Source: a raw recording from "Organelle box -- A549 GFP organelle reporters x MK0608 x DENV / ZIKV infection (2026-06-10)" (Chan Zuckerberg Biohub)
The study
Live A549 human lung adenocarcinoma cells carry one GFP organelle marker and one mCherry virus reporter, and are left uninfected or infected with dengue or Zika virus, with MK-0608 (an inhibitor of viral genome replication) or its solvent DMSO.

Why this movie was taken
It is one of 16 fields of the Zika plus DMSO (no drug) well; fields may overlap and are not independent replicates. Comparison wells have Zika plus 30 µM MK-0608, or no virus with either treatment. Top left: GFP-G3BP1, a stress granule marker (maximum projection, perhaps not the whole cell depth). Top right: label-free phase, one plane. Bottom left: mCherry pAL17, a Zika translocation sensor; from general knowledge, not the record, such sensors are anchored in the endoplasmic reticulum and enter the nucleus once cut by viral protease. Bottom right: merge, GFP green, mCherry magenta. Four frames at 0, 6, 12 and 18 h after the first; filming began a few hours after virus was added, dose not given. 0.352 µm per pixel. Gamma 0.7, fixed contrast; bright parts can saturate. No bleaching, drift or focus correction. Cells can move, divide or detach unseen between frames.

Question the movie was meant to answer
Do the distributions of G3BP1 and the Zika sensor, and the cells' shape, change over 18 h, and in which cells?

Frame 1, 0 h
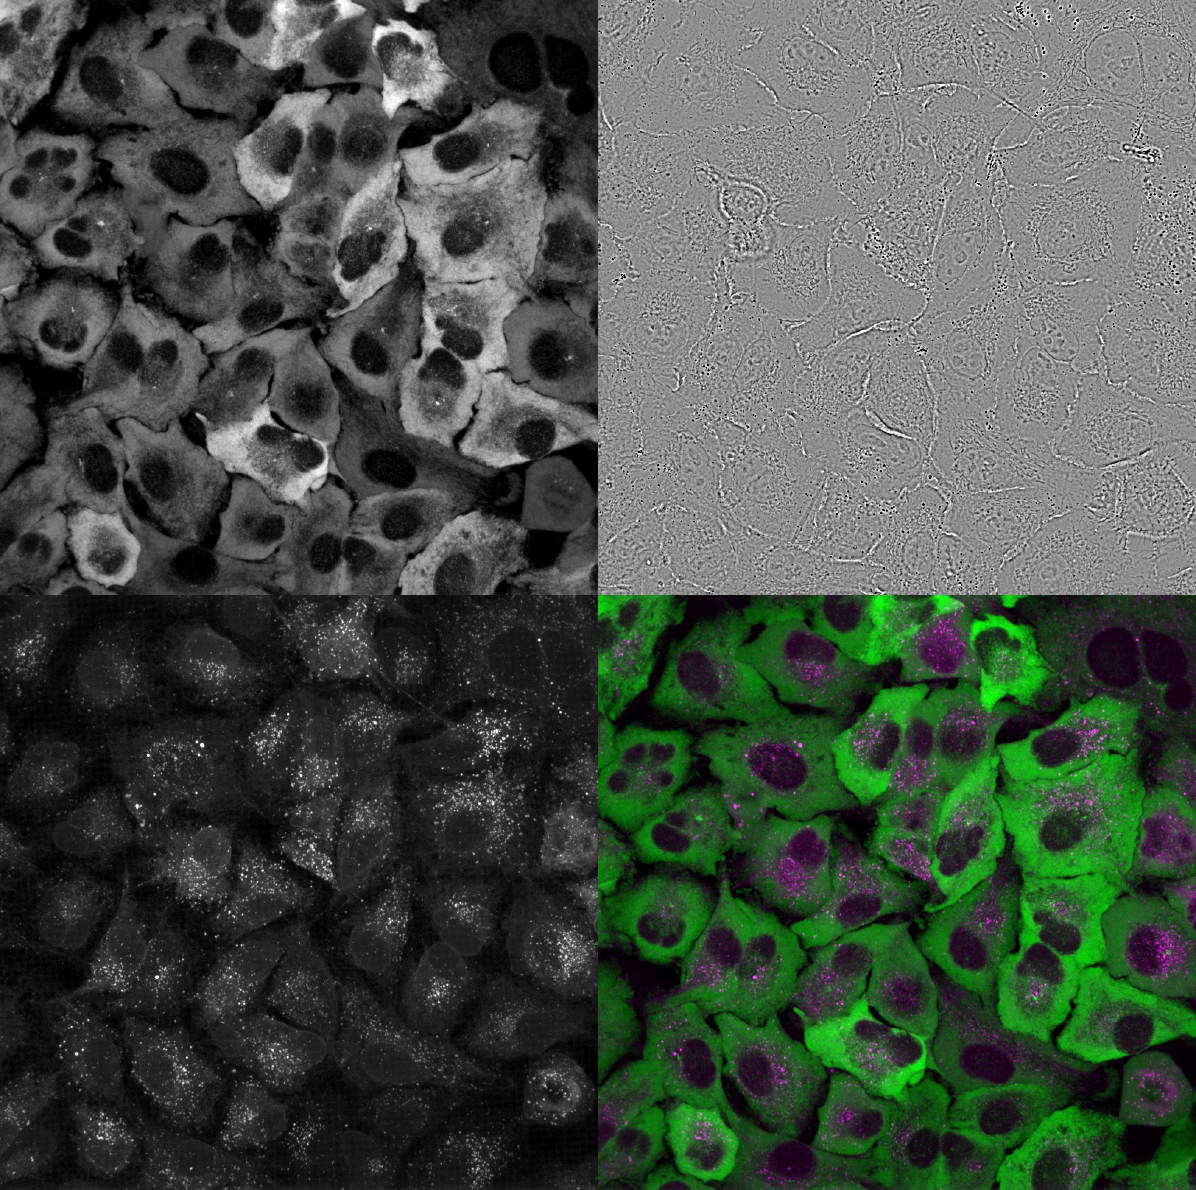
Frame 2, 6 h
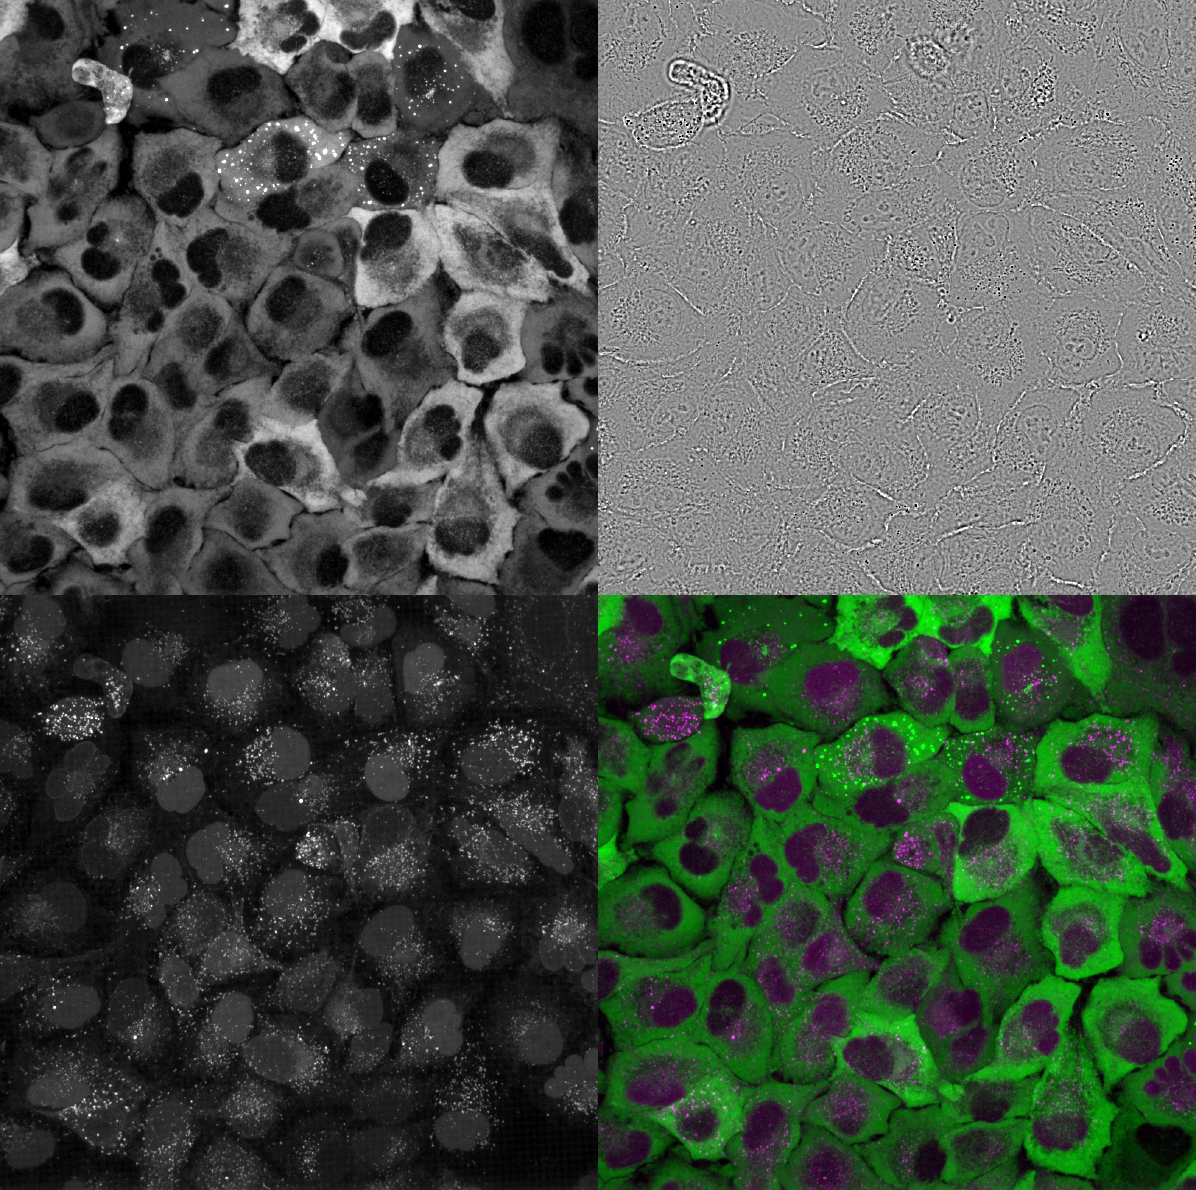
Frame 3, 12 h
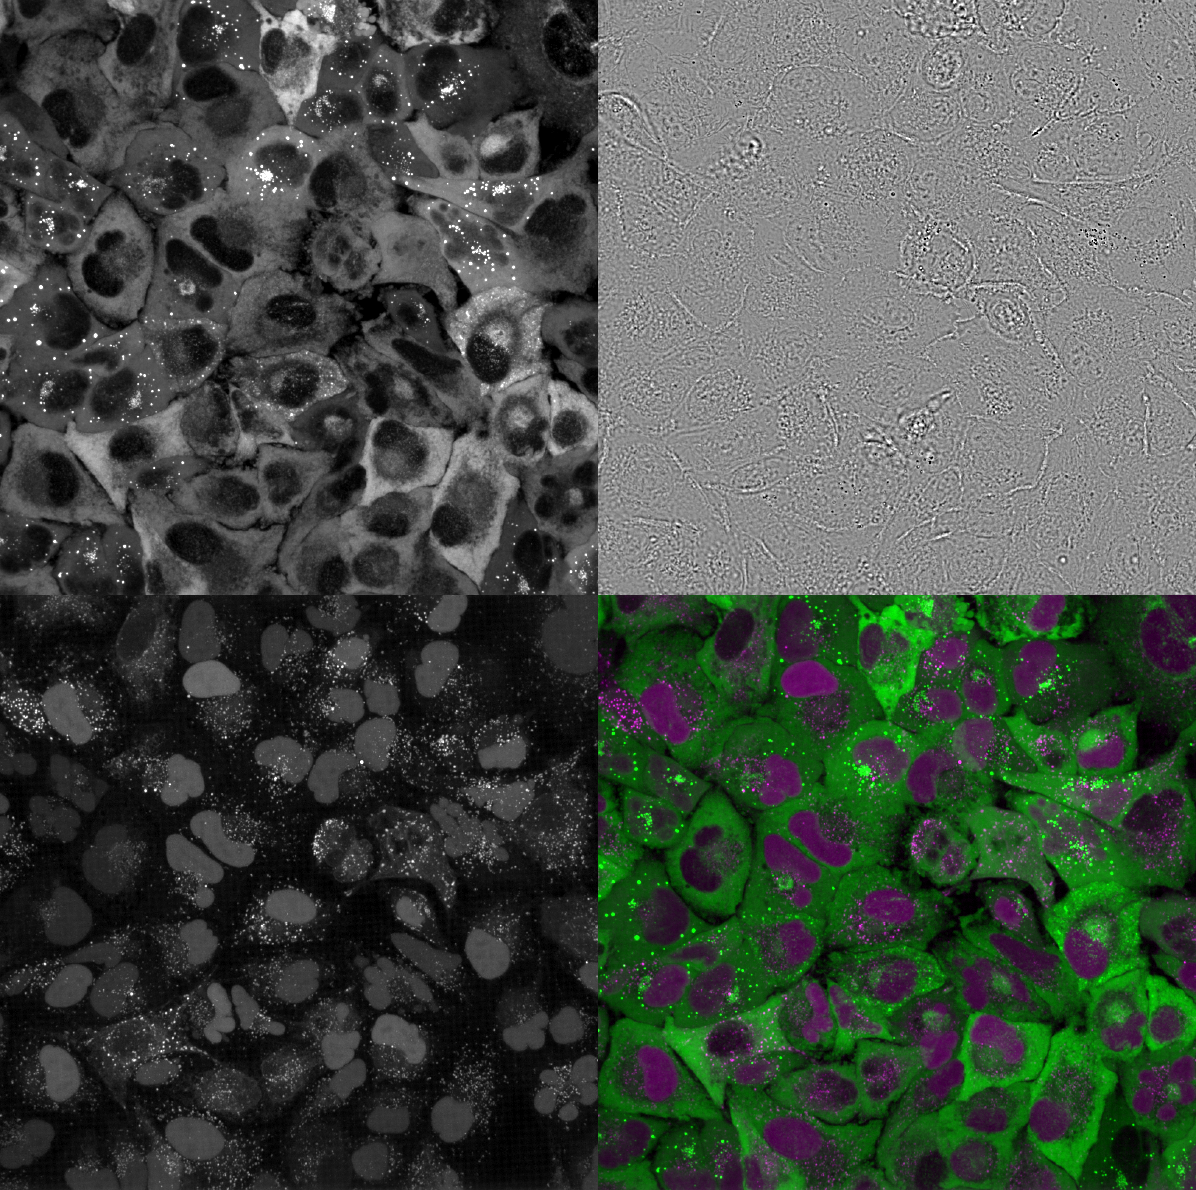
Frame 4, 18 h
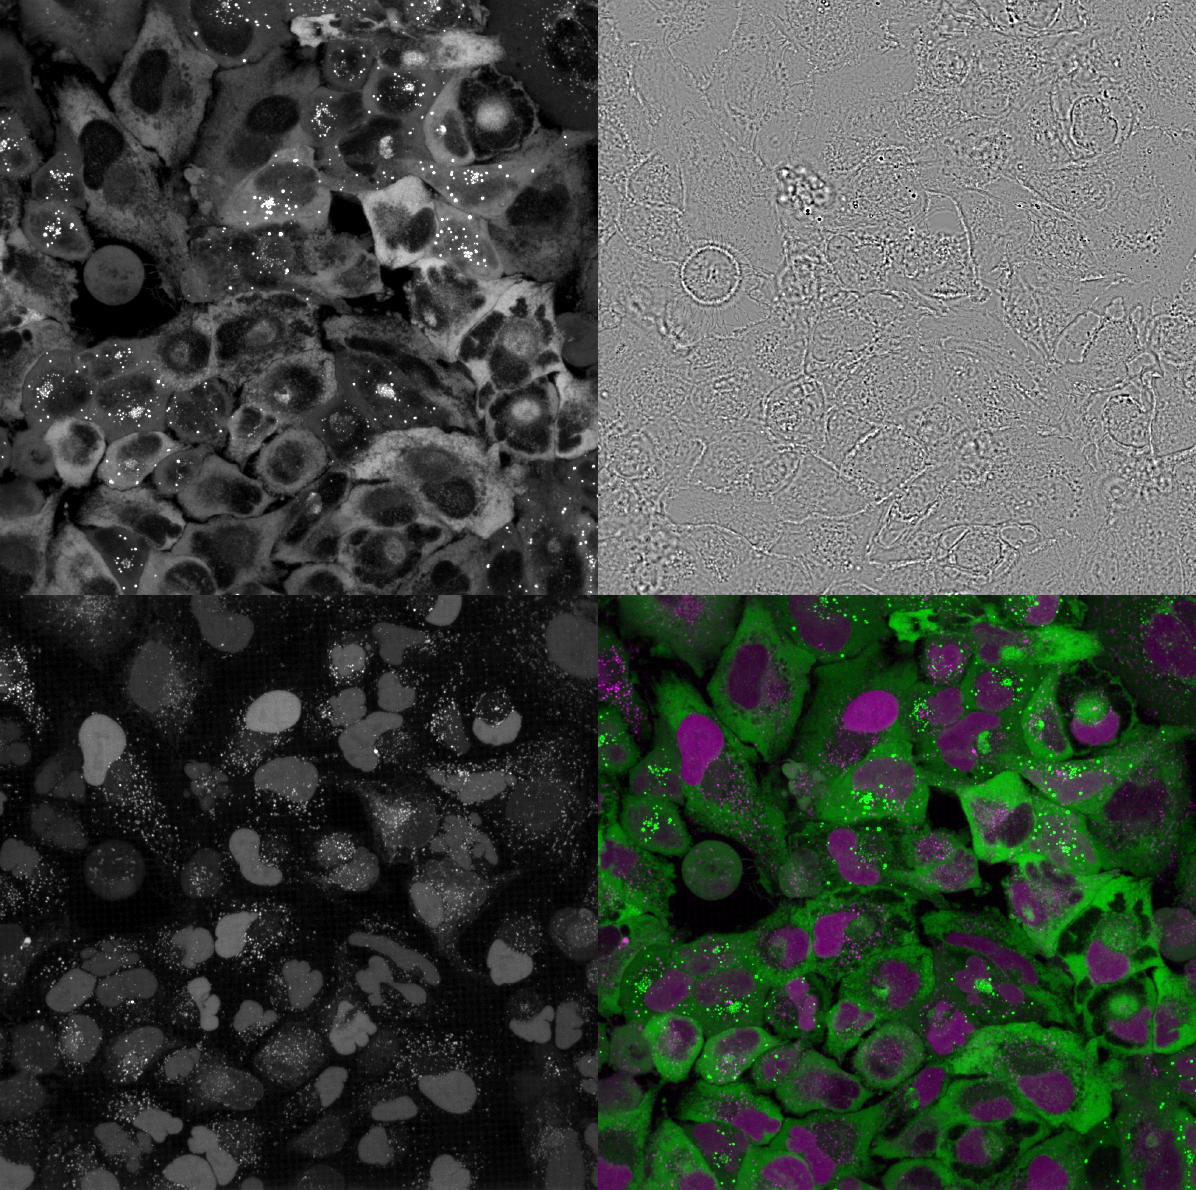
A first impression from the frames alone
A finely speckled G3BP1 state may precede vacuolation, separate from the coarse-granule state. Frames: at 12 h one strongly expressing cell has a juxtanuclear G3BP1 patch and many fine speckles through its cytoplasm. By 18 h the cell at its place has large lobed G3BP1-free spaces and no speckles. Cells with coarse, sparse granules mostly keep them from 12 to 18 h without large vacuoles. Knowledge: stress granules can disassemble, and Zika can cause ER-derived vacuolation. Inference: coarse granules and fine speckles may be two different assemblies with different fates, one persistent and one lost as the ER swells. The notes raise granule-to-vacuole succession, but the difference in assembly type may be the more useful clue. It rests on one cell here, plus one similar cell the notes report in another field.

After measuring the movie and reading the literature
Fine G3BP1 speckles not shown to foretell vacuoles
In Zika-infected lung cells, only 1 of 8 finely speckled cells was clearly riddled with holes six hours later (3 of the 8 showed coarser granules instead), while about 10 of 12 cells with holes had shown no speckles in the previous frame, so speckles are not shown to foretell holes.

The test this idea most needs, whether speckled cells vacuolate more often than others, shows no excess: 1 of 8 finely speckled cells at 12 h clearly vacuolated by 18 h, against about 10 of 132 smooth cells (p=0.49; p=0.14 if one partial cell counts). With eight cells from one well, and 6 h gaps, this is weak evidence of absence, but it removes the support. Denser imaging and molecular markers, which would decide it, do not exist here.

What was seen is real. One strongly expressing cell is diffuse at 6 h, carries fine G3BP1 speckles and a juxtanuclear patch at 12 h, and at 18 h has large lobed G3BP1-free spaces and no speckles. Phase shows the same outlines, and nucleus, neighbour and position support one cell. Maximum projection could misplace foci in depth or hide some, but does not explain a speckled cell beside smooth ones. Five measured coarse cells kept bright foci (18/16, 19/17, 10/12, 29/21, 17/21) without vacuoles. Raw foci counts did not discriminate, so speckle loss rests on the pictures and bright foci.

The fates do not form two tracks. Of ten speckled or mixed cells followed for 6 h, one formed large vacuoles, one small lacunae, two lost speckles without large vacuoles, one had gone, and five showed discrete granules. Backwards, about ten of twelve clearly vacuolated cells were smooth at 12 h, one was speckled, and one kept sparse granules. These are two of the first reader's own refuting outcomes. Tracing was by hand and unblinded; some identities are only probable, and a short speckled stage may have been missed.

Coarse cells vacuolated less often than smooth ones, about 1 of 79, but the difference depends on the cut-off (p=0.014 to 0.295). It is a lead only.

Neither phenotype appears in the one uninfected field opened; the one drug-treated infected field has a few granular cells at 18 h and no large vacuoles.

Best explanation: fine speckling has several outcomes, and vacuolation is a late change seen mainly in granule-free cells. That the spaces are swollen ER, and which kind of granule these are, is inference. Zika vacuolation is established, Zika relocates G3BP1, and the nearest opened paper shows that A549 cells can form two G3BP1 granule classes. The record reports no result. I found no per-cell link between granule class and vacuolation; only that tentative tally is left as new.

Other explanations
1. Two assemblies with different fates, fine speckles marking vacuolation (first reader). For: index cell, one partial cell, two more that lost speckles; coarse granules persist in five measured cells; the point estimate 1/8 lies above the smooth 7.6%. Against: no significant excess (p=0.49; 0.14 with the partial cell); 5 of 10 speckled cells show granules 6 h later; about 10 of 12 vacuolated cells had no speckles at 12 h. About 12%.
2. Two molecular kinds, stress granules and RNase L-dependent bodies, unrelated to vacuoles. For: such bodies are small, round and known in A549 cells, and RNase L shrinks stress granules to that size (PMC7008361); field 0 cell 70,215 goes from irregular plus fine to round foci. Against: no marker here separates them. About 15%; compatible with the best explanation.
3. Artefact. The maximum projection could superimpose foci from different depths or put cytoplasmic speckles over the nucleus, and may miss part of the cell; saturation flattens coarse spots; fixed gamma lifts dim speckle. None readily makes one speckled cell beside smooth neighbours in one frame, nor the phase outlines. Below 5% for the index cell; apparent speckle loss by a shift of cell depth cannot be fully excluded.
4. Different cells at 12 and 18 h in the index case. Nucleus, neighbour and position argue against. About 5%.

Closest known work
Nearest: PMC7008361 (passages opened): in A549 cells RNase L gives small round G3BP1 bodies distinct from stress granules, and in U-2 OS cells shrinks preformed granules to that size. Same: two G3BP1 granule classes, same cell line. Differs: poly(I:C), no Zika, no vacuoles.
PMC6971992 (passages opened), review: Zika causes ER-derived vacuoles and paraptosis-like death (citing Monel 2017, not opened) and impedes stress granules. Differs: no per-cell link between granule type and vacuoles in the passages read.
PMC6613768 (passages opened): Zika in Huh7; 1-25% of unstressed infected cells have granules depending on marker; G3BP1 co-localises with dsRNA. Differs: fixed cells, no fate.
PMC8177694 (passages opened): heterogeneous single-cell RNase L responses; cites Zika replicating despite RNase L. No vacuole link seen.
PMC10754076 (abstract only): perinuclear flavivirus replication compartments. PMC8857493 (abstract only): flavivirus-driven stress granule disassembly.
Left as new: only the per-cell tally that persistent coarse granules and vacuoles seldom coincide, which is tentative.

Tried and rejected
Relative-contrast puncta counts did not separate classes. The amplitude metric separates coarse cells by bright foci but does not isolate fine speckles, and gave a false dark fraction (0.16) in an uninfected ellipse at 12 h because of gaps and nuclei, so vacuoles were scored by eye with phase. A check first subtracted the fine cells from the smooth group; a check corrects this, assuming they were counted as granular, as the overlay shows for most. Automatic foci counts cannot tell fine from coarse cells (index cell 17), so the fine class is a hand list. High expression is not required for speckling: main 290,385 and field 11 465,255 are medium or dim. Main 435,300 and field 11 130,395 were left out of the vacuole tally because their ancestor is uncertain. Tests not possible here: denser sampling, ER marker, stress granule or RNase L markers, an independent well. The remaining drug and uninfected fields were not opened (limit of five).

